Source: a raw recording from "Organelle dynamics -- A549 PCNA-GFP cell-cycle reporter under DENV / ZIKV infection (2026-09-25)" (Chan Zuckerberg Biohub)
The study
Live A549 human lung adenocarcinoma cells, endogenously tagged with PCNA-GFP, were left uninfected or infected with Dengue or Zika virus at MOI 5 (70,000 cells seeded per well). They were imaged in 3D on the mantis correlative label-free and light-sheet microscope.

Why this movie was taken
It is one of 33 fields from uninfected control well C2, the comparison for the Dengue (C3) and Zika (C4) wells. It was not chosen for what it shows and may be uneventful. Left: PCNA-GFP fluorescence (white), a reporter of DNA replication foci in S phase. Right: label-free phase of the same field, one plane. There are 91 frames, 30 min apart, from 3 h to 48 h after the other wells were infected; 0.227 µm per pixel. The fluorescence is a projection that may not span the cells' whole depth, reduced in size, with gamma 0.55 and fixed contrast; the brightest parts can saturate. Bleaching, drift and focus are uncorrected. Fields of one well can overlap, so they are not independent replicates. No channel reports infection, and the archive's virtual stains are not shown.

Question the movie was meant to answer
Without virus, how do the PCNA signal, the nuclei and the cells in the field behave over these 45 h?

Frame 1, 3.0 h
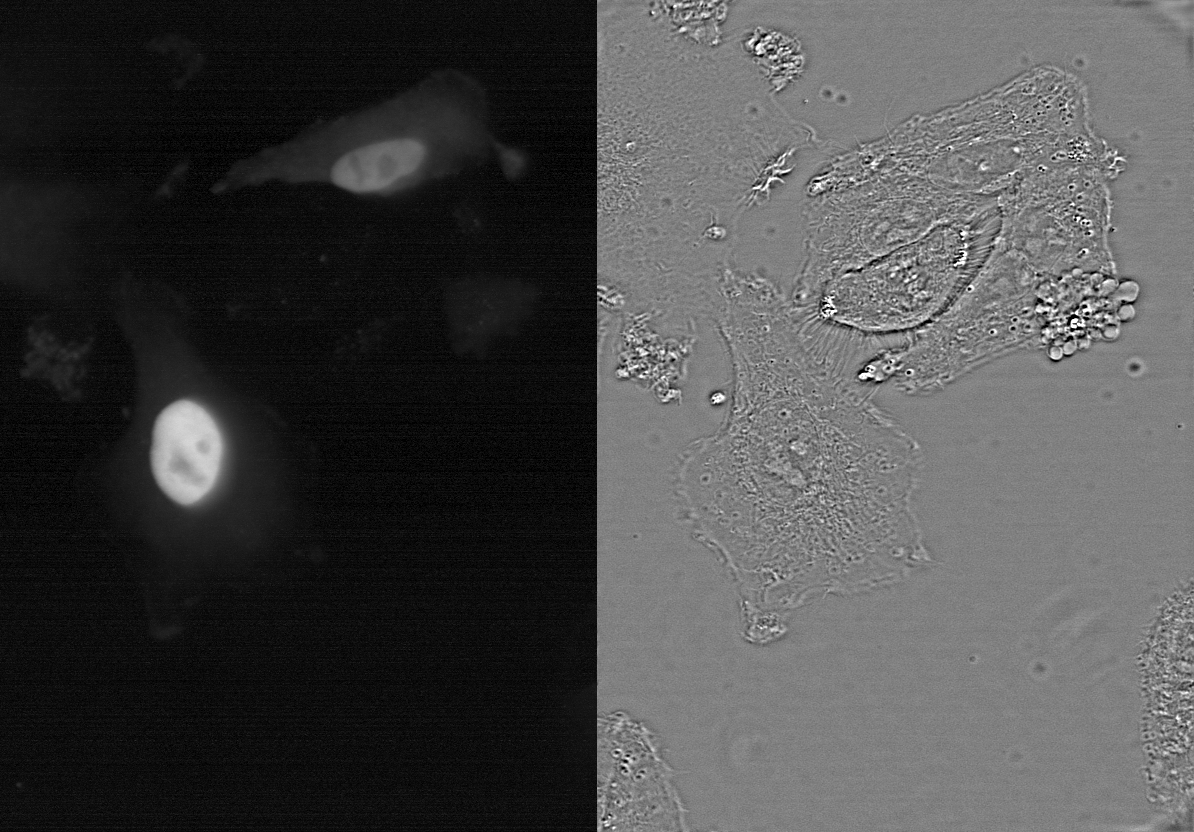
These are A549 lung adenocarcinoma cells, flat and motile on the substrate, with PCNA tagged at its own gene. PCNA is the ring-shaped clamp that tethers DNA polymerases to the template. In other work, it is diffuse in the nucleus in G1 and G2, gathers into foci at replication sites during S phase, and disperses through the cell at mitosis. These uninfected cells provide the baseline of cycling, movement and death for the virus wells.

Two cells now hold clear nuclear PCNA. The spread central cell has much more than its elongated neighbour, and both also have a faint cytoplasmic pool. In the bright nucleus PCNA is nearly even except where nucleoli exclude it, with no distinct foci, so it is probably outside mid or late S phase; fine early-S foci could be blurred or hidden by near-saturation, and one frame cannot separate G1 from G2.

Other cells in phase lack a comparable nuclear signal, either because they express little tagged PCNA or because their nuclei lie outside the projected depth. Among them, a compact cell nestled against its neighbours is fringed by retraction fibres, showing that it has pulled in its margin while staying anchored. A cluster of round blebs beside the upper group is probably a dying cell or its remains.

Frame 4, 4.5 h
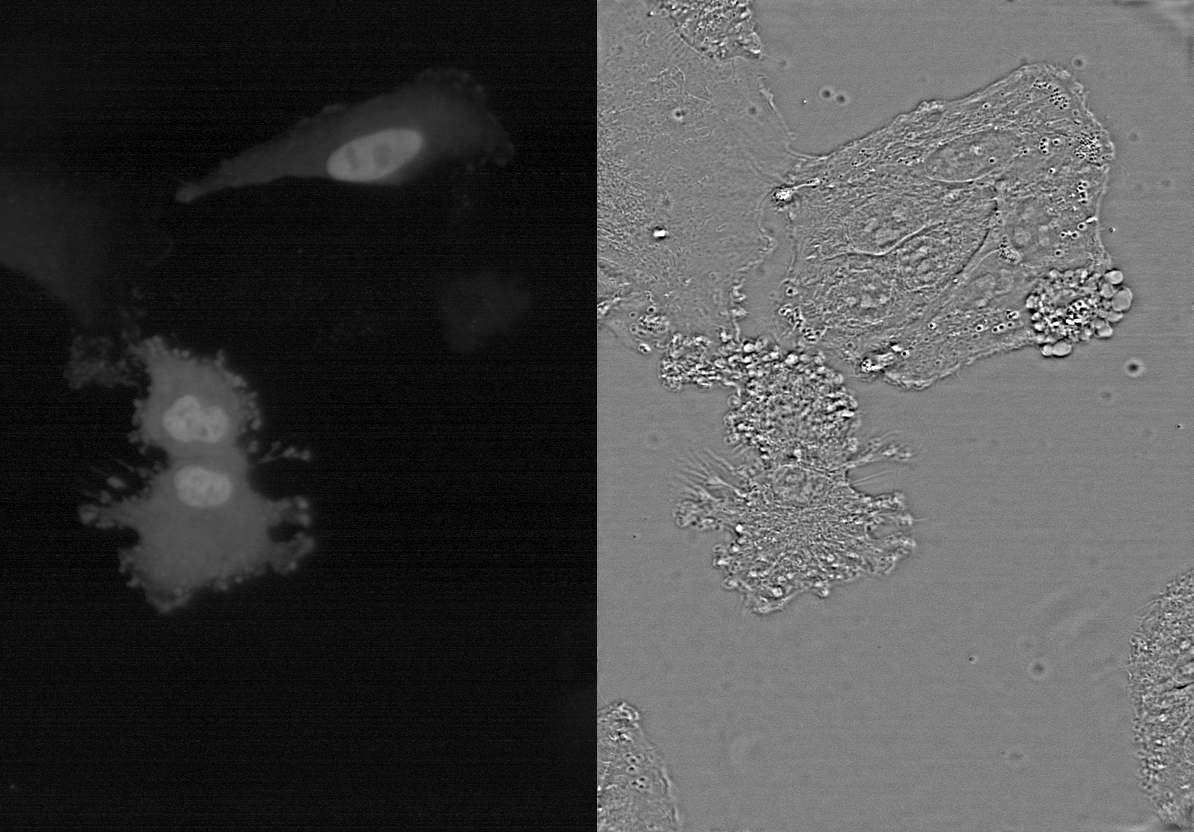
The bright central cell has divided, so its even PCNA at 3.0 h was that of late G2, not G1. At 3.5 h its nucleus was still intact, but the smaller nucleolar gap had faded and PCNA looked mottled, probably prophase nucleolar disassembly and chromatin condensation. By 4.0 h the nuclear envelope had broken down: PCNA filled the whole rounded cell, which was already furrowing among retraction fibres. Total PCNA signal more than halved in that round cell, yet by 4.5 h it is back to about its earlier level. The clamp was therefore spread out, not destroyed, and the tall cell probably rose beyond the projected depth. Now two small, lobed daughter nuclei are reaccumulating PCNA, presumably by import through rebuilt envelopes, while much remains cytoplasmic. The daughters respread with knobbly margins and still adjoin at a narrow waist; abscission cannot be judged.

The compact cell I described as merely retracted was in mitosis: it had split in two by 3.5 h, and its daughters have flattened among their neighbours. Neither has detectable PCNA-GFP, so this reporter misses some divisions. The elongated cell's nucleus remains in interphase.

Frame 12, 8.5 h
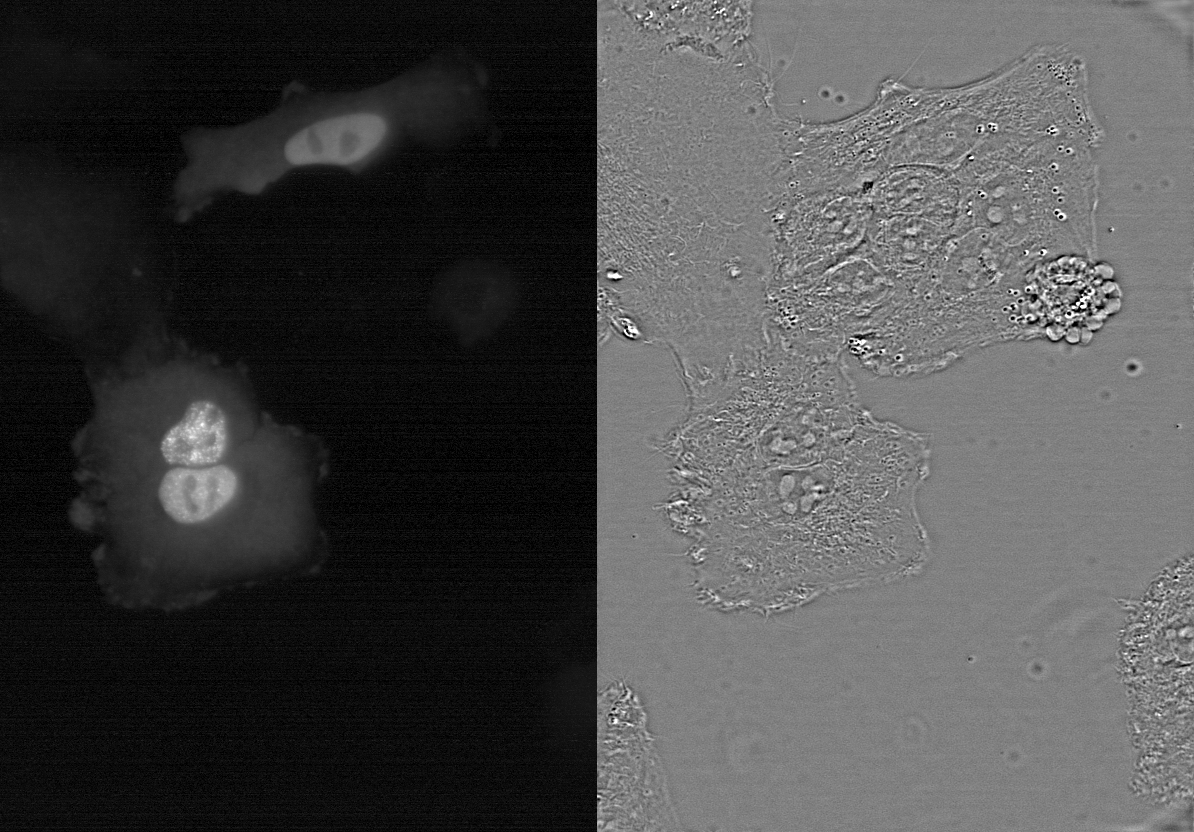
Both daughter nuclei are probably starting S phase almost together, the upper one slightly ahead. Until 8.0 h they grew and filled with PCNA while nucleoli re-formed as distinct gaps, as in G1. By 8.5 h, within one frame, PCNA had gathered into many bright foci in the upper nucleus, while the lower one shows only its first faint, fine ones. The elongated cell's nucleus stays smooth, so a focus change is unlikely to be the cause. Clamps are presumably being loaded at newly fired origins; repair foci are less likely given the number and timing. G1 thus lasted only about 4.5 h. A549 cells lack p16 and carry mutant KRAS, which may favour quick re-entry.

The daughters have flattened and closed the gaps beside their waist, and their nuclei now nearly touch. Sisters often keep time through inherited regulators, but shared cytoplasm could also synchronise them; failed abscission remains possible.

In the upper group another cell without detectable PCNA-GFP divided: it was a sphere on retraction fibres at 7.5 h and two flattened, nucleated cells by 8.5 h.

The elongated cell has broadened its thin tail into a lamella, with its nucleus shifting that way. The blebbed cell has not recovered.

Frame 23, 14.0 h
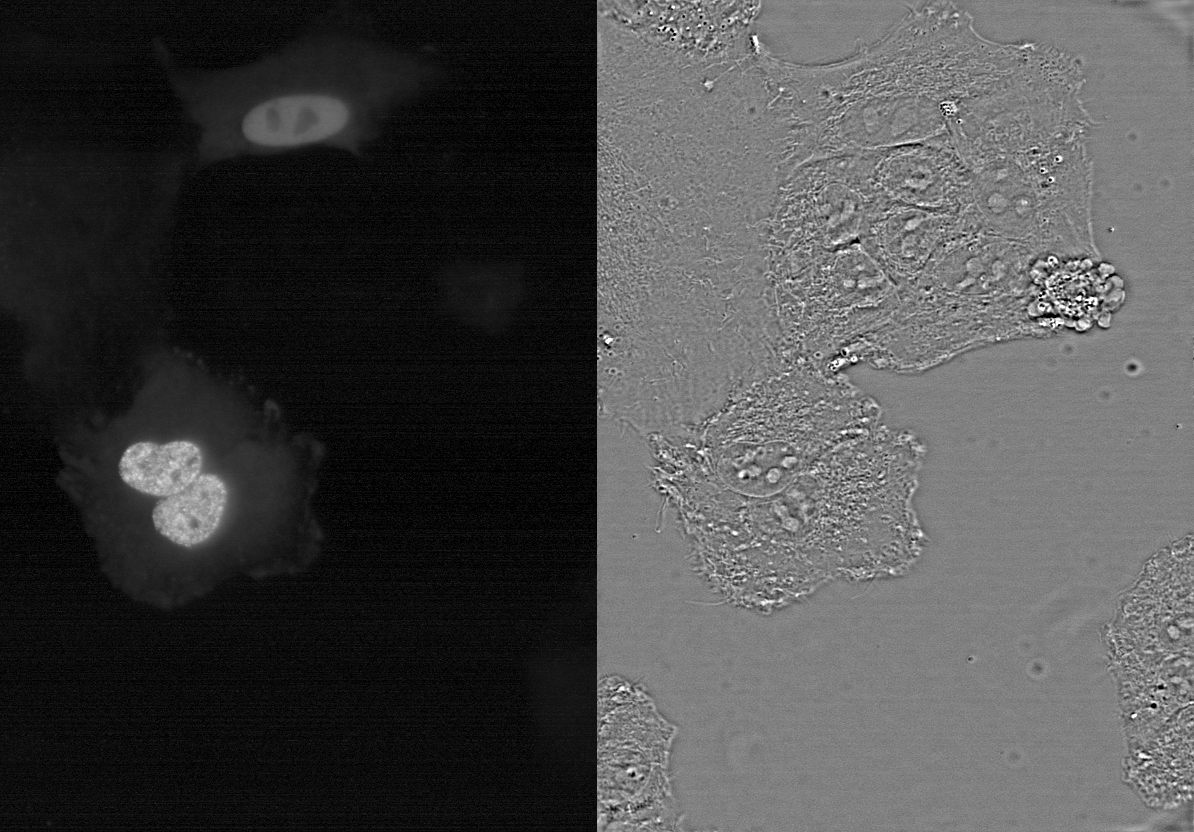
Both daughter nuclei are still replicating 5.5 h after entering S phase. The lower one, which lagged by about half an hour, matched its sister by 9.0 h. PCNA foci were most contrasted at about 9.5–10.5 h, then became a finer, more even grain as the nuclei enlarged and the nucleolar gaps shrank. This probably reflects clamps unloading from finished replicons and loading at newly fired ones. The few large foci typical of late S have not appeared.

A narrow cleft ran inward between the sisters at about 11–13 h, which favours two separate cells. Yet by 14.0 h the nuclei had shifted and touch or overlap in projection, so overlapping sisters or shared cytoplasm both remain possible.

The elongated cell withdrew its trailing process by 13.0 h and spread outward, its nucleus smooth throughout. Eleven hours without foci argues against ordinary S phase, but not between G1, G2 and arrest. Two cells at opposite field edges briefly contracted among retraction fibres, one at 9.5 h and one at 12.5–13.0 h, and each then flattened again. Both were probably dividing.

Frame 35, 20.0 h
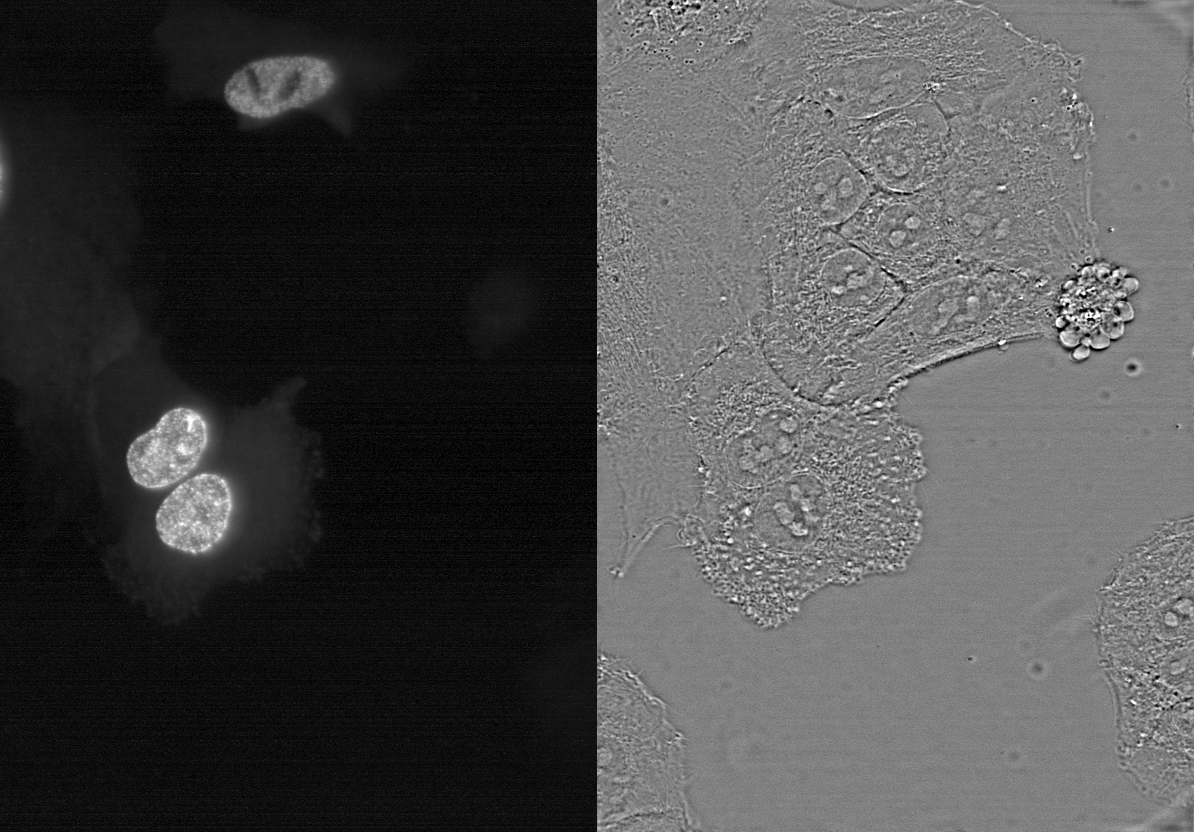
The elongated cell has entered S phase. Its nuclear PCNA was still smooth at 15.0 h but had gathered into foci by 16.0 h, and the foci persist to 20.0 h, with the nucleolar gaps standing out sharply. Clamps are presumably loading at fired origins. This makes G1 or a G0-like pause the best reading of its smooth nucleus since 3.0 h, rather than G2. The wait of at least 12 h contrasts with the daughters' 4.5 h G1, so timing varies widely without virus.

The daughters are still replicating after 11.5 h. At 20.0 h PCNA marks the nuclear rims more strongly, and coarse patches have appeared in the upper nucleus. This probably marks a shift toward mid-to-late S, when peripheral and perinucleolar heterochromatin is copied, although sharper focus could contribute. The nuclei have moved apart, but no clear boundary between them settles abscission.

The large neighbour spreads along their flank, and from 17.0 h a PCNA-bright nucleus, probably its own, edges into view. The upper group's free margin has tightened into a concave arc, suggesting actomyosin tension between its anchored ends.

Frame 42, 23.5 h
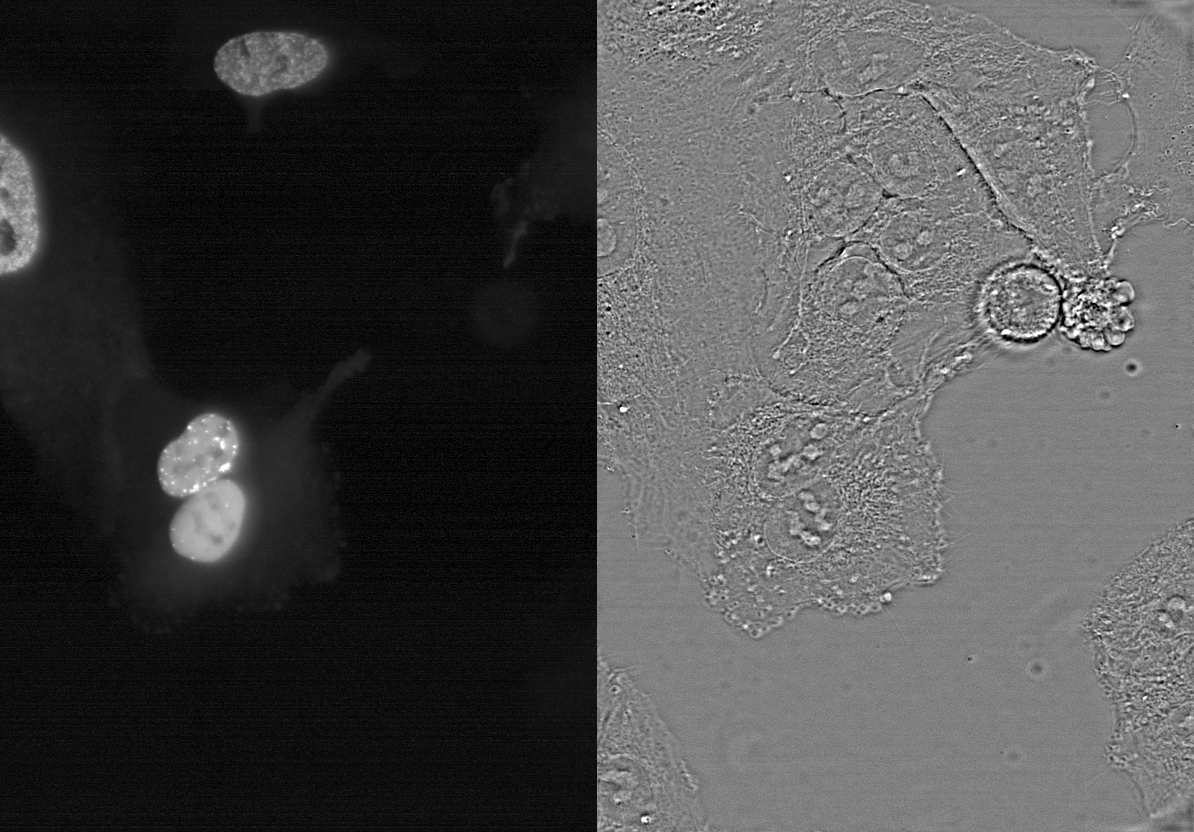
The daughter nuclei have gone through late S phase, and the lower one has finished first. By 22.0–22.5 h PCNA had collected into large, bright foci in both, supporting the earlier late-S reading: remaining clamps were probably clustered on late-copied heterochromatin. By 23.0 h most PCNA in the lower nucleus was diffuse again, with a few small residual foci, and by 23.5 h it is almost smooth, with clamps presumably unloaded at G2 entry. Its sister was still coarsely spotted at 23.0 h and by 23.5 h keeps only scattered foci over a diffuse pool, so it trails by about half an hour, much as it led into S phase. S phase thus lasted about 14.5–15 h in the lower nucleus, slightly longer in its sister. This small stagger does not settle abscission, since nuclei sharing cytoplasm can finish separately.

The elongated cell remains finely speckled, still replicating. The neighbour's nucleus entering at the edge is also granular, probably in S phase.

Beyond the blebbed cell, a faintly PCNA-positive cell spreads its ruffled margin in from the far edge. Between 23.0 and 23.5 h, the cell along the upper group's concave margin rounded into a smooth sphere, leaving strands behind. Mitotic entry is likeliest, though detachment before death is possible; it lacks detectable PCNA-GFP.

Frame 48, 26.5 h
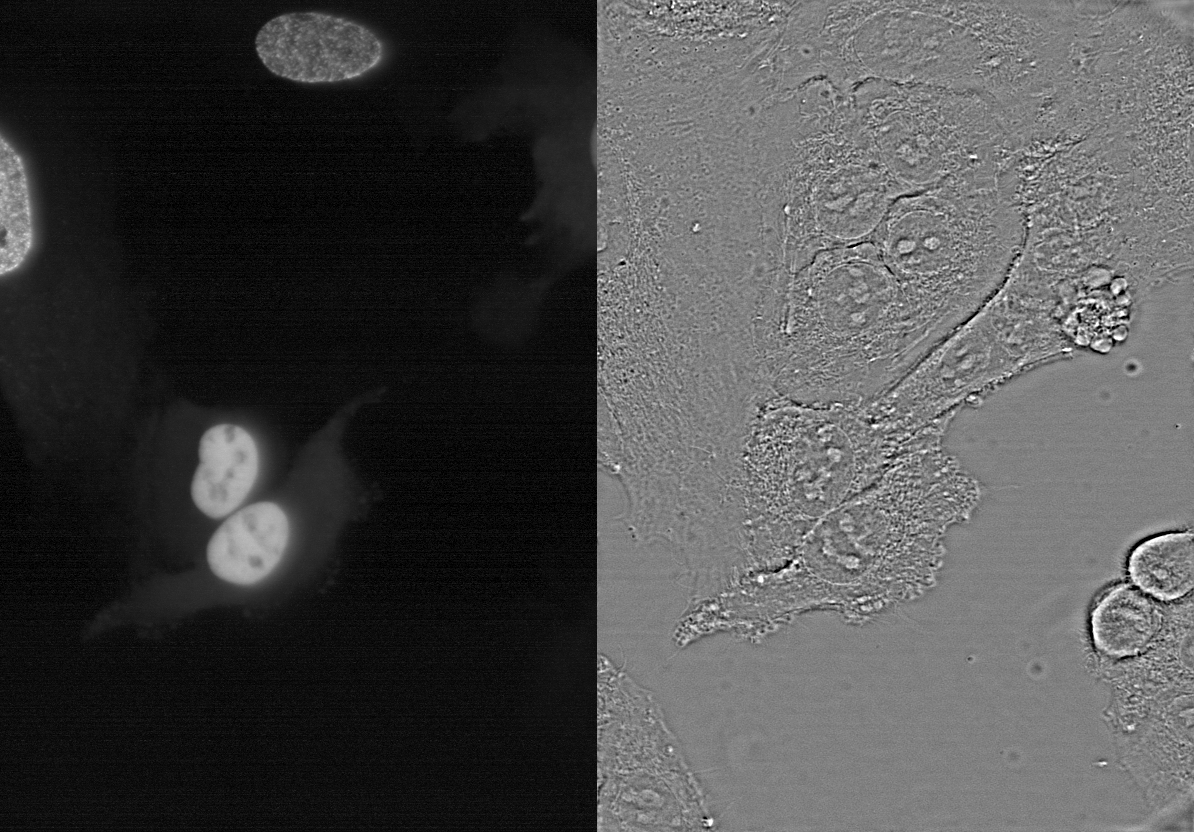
Both daughters are now probably in G2. The upper nucleus lost its last large PCNA foci by 24.0 h, about half an hour after its sister, giving an S phase of roughly 15–15.5 h. Both have stayed smooth since, with crisp nucleolar gaps showing no sign yet of prophase. By 26.5 h a seam runs between the nuclei, and the lower cell's cytoplasm holds more PCNA than its sister's. Unequal pools on either side of a boundary favour completed abscission over the shared cytoplasm I had left open.

The sphere at 23.5 h was mitotic rather than dying: it flattened into a strip by 24.0 h that later appears to hold two nuclei. Its triangular neighbour rounded at 25.5 h and was elongating by 26.0 h, probably another division. A cell at the field edge rounded by 26.0 h and had cleaved into two by 26.5 h. None shows detectable PCNA-GFP, so the reporter misses much of this culture's proliferation.

The faintly PCNA-positive cell beyond the blebbed cell has spread further in and closed against the upper group. The elongated cell and the edge neighbour remain speckled, still replicating.

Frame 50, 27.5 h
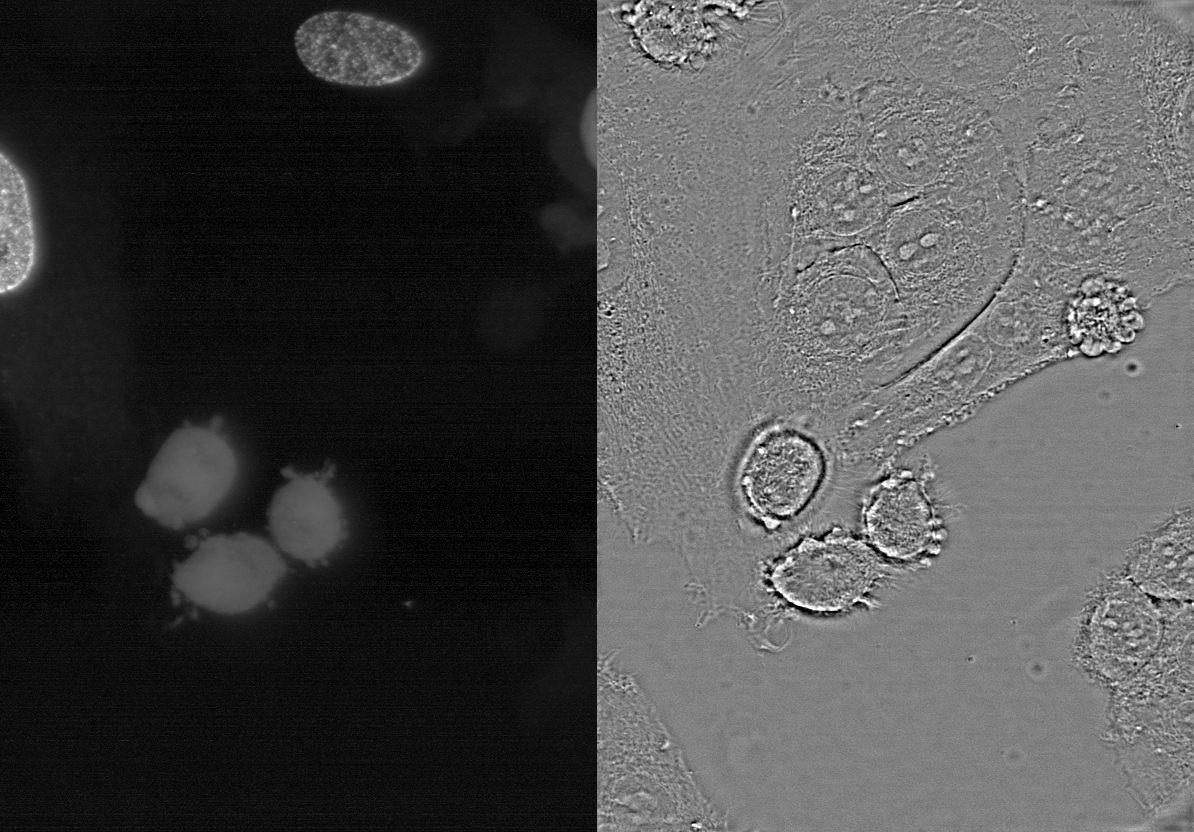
Both sister cells have entered mitosis, the lower one first, confirming that they were in G2. By 27.0 h the lower cell's nuclear envelope had broken down and PCNA filled a contracting cell edged with retraction fibres. Its sister, only a seam away, kept PCNA in an intact, indented nucleus. That contrast is strong evidence that they were already separate cells. By 27.5 h the lower cell has cleaved into two knobbly daughters, with no re-formed nuclei evident, while its sister has rounded and released its own PCNA. Total PCNA signal again dips while the cells are round, as it did at 4.0 h.

G2 thus lasted about 3.5–4 h in each sister, preserving their half-hour stagger. The lower cell's full cycle, from cleavage to cleavage, took about 23.5 h, more than half of it in S phase.

The elongated cell's PCNA foci look coarser, perhaps advancing through S phase. The cell that spread in beyond the blebbed cell now shows the edge of its nucleus, with smooth PCNA. The pair that cleaved at 26.5 h has flattened. A cell at the upper field edge has pulled in and become rough; mitosis or death remains undecided.

